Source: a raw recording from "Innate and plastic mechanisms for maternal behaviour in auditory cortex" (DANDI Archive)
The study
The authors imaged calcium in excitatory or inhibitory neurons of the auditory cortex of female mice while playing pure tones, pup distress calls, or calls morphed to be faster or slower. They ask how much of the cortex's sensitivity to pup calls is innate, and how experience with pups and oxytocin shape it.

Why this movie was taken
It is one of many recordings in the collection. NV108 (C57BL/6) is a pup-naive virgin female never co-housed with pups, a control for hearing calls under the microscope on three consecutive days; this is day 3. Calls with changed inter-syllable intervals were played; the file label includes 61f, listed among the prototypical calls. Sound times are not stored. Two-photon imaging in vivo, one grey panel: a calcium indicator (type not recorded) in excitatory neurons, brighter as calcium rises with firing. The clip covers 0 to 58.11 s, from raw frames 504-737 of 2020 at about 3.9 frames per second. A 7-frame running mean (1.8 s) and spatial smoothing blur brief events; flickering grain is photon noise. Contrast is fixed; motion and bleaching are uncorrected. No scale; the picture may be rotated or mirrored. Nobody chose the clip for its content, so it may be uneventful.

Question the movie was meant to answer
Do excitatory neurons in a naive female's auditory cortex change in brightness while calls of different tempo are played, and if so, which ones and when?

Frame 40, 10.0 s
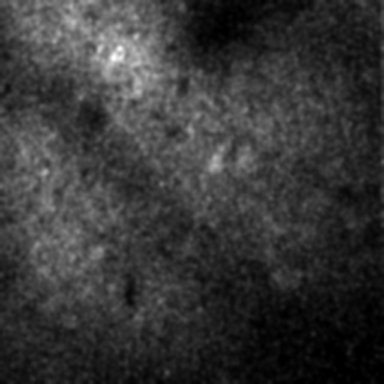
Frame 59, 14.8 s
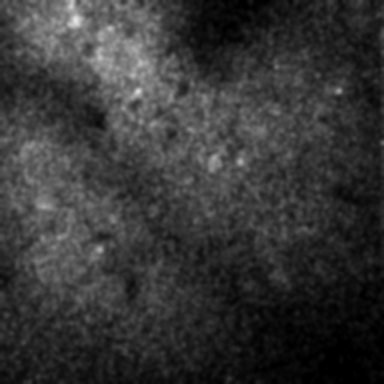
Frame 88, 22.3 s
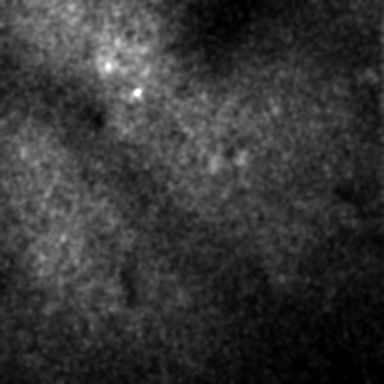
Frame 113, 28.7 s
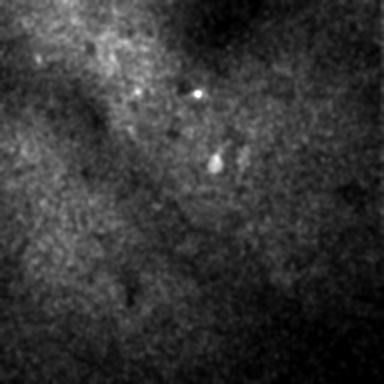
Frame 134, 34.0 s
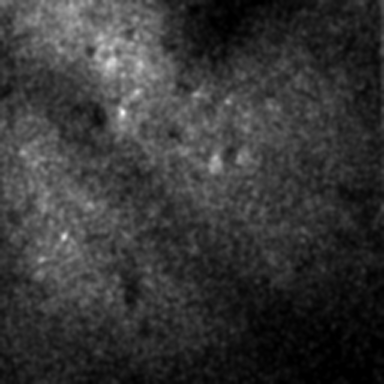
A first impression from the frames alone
The same set of small sites lights up twice, about 39 s apart, both times after the central cell strengthens. Frames: the flanking spots, lower-edge spot, dark-band-edge spot and far-edge spot stand out around 11.5-14.8 s, and largely the same sites return at 49.2-53 s. The flanking spots come first and the dark-band-edge spot peaks later (about 12.3 s and 53.5 s). Both series follow a central-cell rise (9-10 s, 45.6 s) and a broad neuropil rise (near 10 s, near 50 s). The notes describe pieces but not a repeated set with a repeated order. Inference: this could be one branching axon or dendrite, or a small ensemble replayed in sequence. Recurrence could also reflect the focal plane returning to the same depth.

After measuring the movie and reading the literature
Two joined spots light twice; no proven replay
In one mouse's auditory cortex, two neighbouring bright spots that look like parts of one fine nerve process lit together twice in a minute, and a third spot lit a second or two later both times, but a repeated sequence across a wider set of sites was not shown and the bright cell nearby did not reliably set it off.

Tests that could not be run, or came out against the claim, come first. Whether the series followed a sound cannot be tested, because sound times are missing. Whether the order holds in unsmoothed data, or over all 2020 raw frames, could not be tested. The set-level repeat is not above shuffles (P=0.15; P=0.21). My depth test was too insensitive to exclude a focus change.

What is seen: two spots beside a small dark profile brighten together at 10-12 s and 49-53 s, 2 of 2 series, and at no other time above threshold. They survive without registration. A dark-band spot follows in 2 of 2 series, about 1 s and then 2.5 s later. It also rises slightly alone near 36 s, and about 6% of random shifts match as well, before correcting for having picked the pair. Of the five sites named by the first reader, three hold, one is marginal and one fails.

The plain reading is one neurite lighting twice. In the second event the spots are bridged and run into a shaft and side branch. The first event shows the knot, but its thin branches are not secure (P=0.08), and the spots do not correlate significantly outside these events (P=0.07). Dendrite or axon, parent cell and cause are untested.

The central cell is not a reliable trigger. It is higher at 28.7 and 43 s with the spots silent than at the first event, where it leads by one frame; before the second event it leads by about 4 s.

Could the processing have made it? The 7-frame mean spreads each event over 1.8 s, so the one-frame lead is unresolved and the 1 s lag in the first series is uncertain; the 2.3-2.6 s lag exceeds the window. Averaging cannot create two spots at fixed places at two distant times. Display saturation hides later boosts of the central cell. A single optical plane with 1-2 px motion in the second series could bring a bright process into view; I cannot rule this out. The 58 s excerpt limits the count to two.

It did not repeat in 0 of 2 same-field movies: nothing clear in rec_15980697, and in rec_15980687 the flanking pair rose once, weakly, without the follower. Twice-coactive site pairs also occur in other movies.

Branches of one neuron sharing calcium events are known in auditory cortex (PMC9233502) and visual cortex (PMC6974354). The source paper could not be opened; the record is silent. What remains new is only an unproven follower spot.

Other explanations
(1) Depth or motion change revealing a bright process: NOT excluded. My rest-of-field test (r about -0.03) failed its positive control: injected shared shifts of 0.5-1 px, 1-2 px defocus or a 10-20% blend of another day's image barely moved it (-0.041 to between -0.043 and -0.016), and 2 px or a 40% blend gave only 0.025-0.058. Against it: event 1 shows little whole-field shift, and the spots rise 5-14 z while silent at all other times. For it: by frames 190-194 the right region is displaced by up to 1.6 px in x, and by frames 198-212 all regions move 1-2 px, so I cannot say the second event began before motion. About 0.2.
(2) Ordered ensemble replay: two units, two series, set tests not significant, dark-band spot also fires alone, 0 of 2 same-field movies repeat it; about 0.06.
(3) Dendrite of the central cell filled by its spikes: the shaft runs towards that cell, but the spots are silent at the 28.7 s and 43 s rises and 4 s late at the largest. Propagation failure or saturation could hide a link; about 0.2, compatible with one neurite.
(4) Common sound or arousal trigger: untestable, no sound or movement times; about 0.3, compatible with one neurite.
(5) Photon noise: unlikely; 116 sites exceed z 6 against 6 in the sign-flipped control, though positive skew is expected of any fluorescence.

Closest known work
Nearest: PMC9233502 (opened), auditory cortex layer 2/3 dendrites: branches of one neuron typically act alike, sometimes one branch alone. Same area and kind of event; differs in fear conditioning and in tracing branches to somata. PMC6974354 (opened), layer 5 visual cortex: sibling branches share events (r=0.92) while about 40% of somatic events fail to reach the tuft. Same: joint branches, somatic events without them; differs: identified neurons, 120 Hz, almost all tuft events also in the soma. PMC6737089 (opened): variable-size somatic ensembles in auditory cortex tested against temporal shuffles; no ordered subcellular replay in the passages read. PMC5614559 (not opened): thalamic axon calcium in auditory cortex. PMC12685297 (not opened): repeats of one sound recruit differing ensembles. Left as new: only the unproven dark-band follower.

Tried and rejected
Depth-return test by masked block correlation: withdrawn as evidence after its positive control failed. My earlier statement that the flank rise preceded motion: withdrawn, because one region already moves at frames 190-194. Whole-pattern repeat at 4.3 SD: carried mostly by the flanking pair. Lower-edge site: not a member. First central-cell region: misplaced in a check, replaced in checks. Thin-branch template in event 1: P=0.08. Set-level shuffles: not significant. Raw unsmoothed frames were not available.

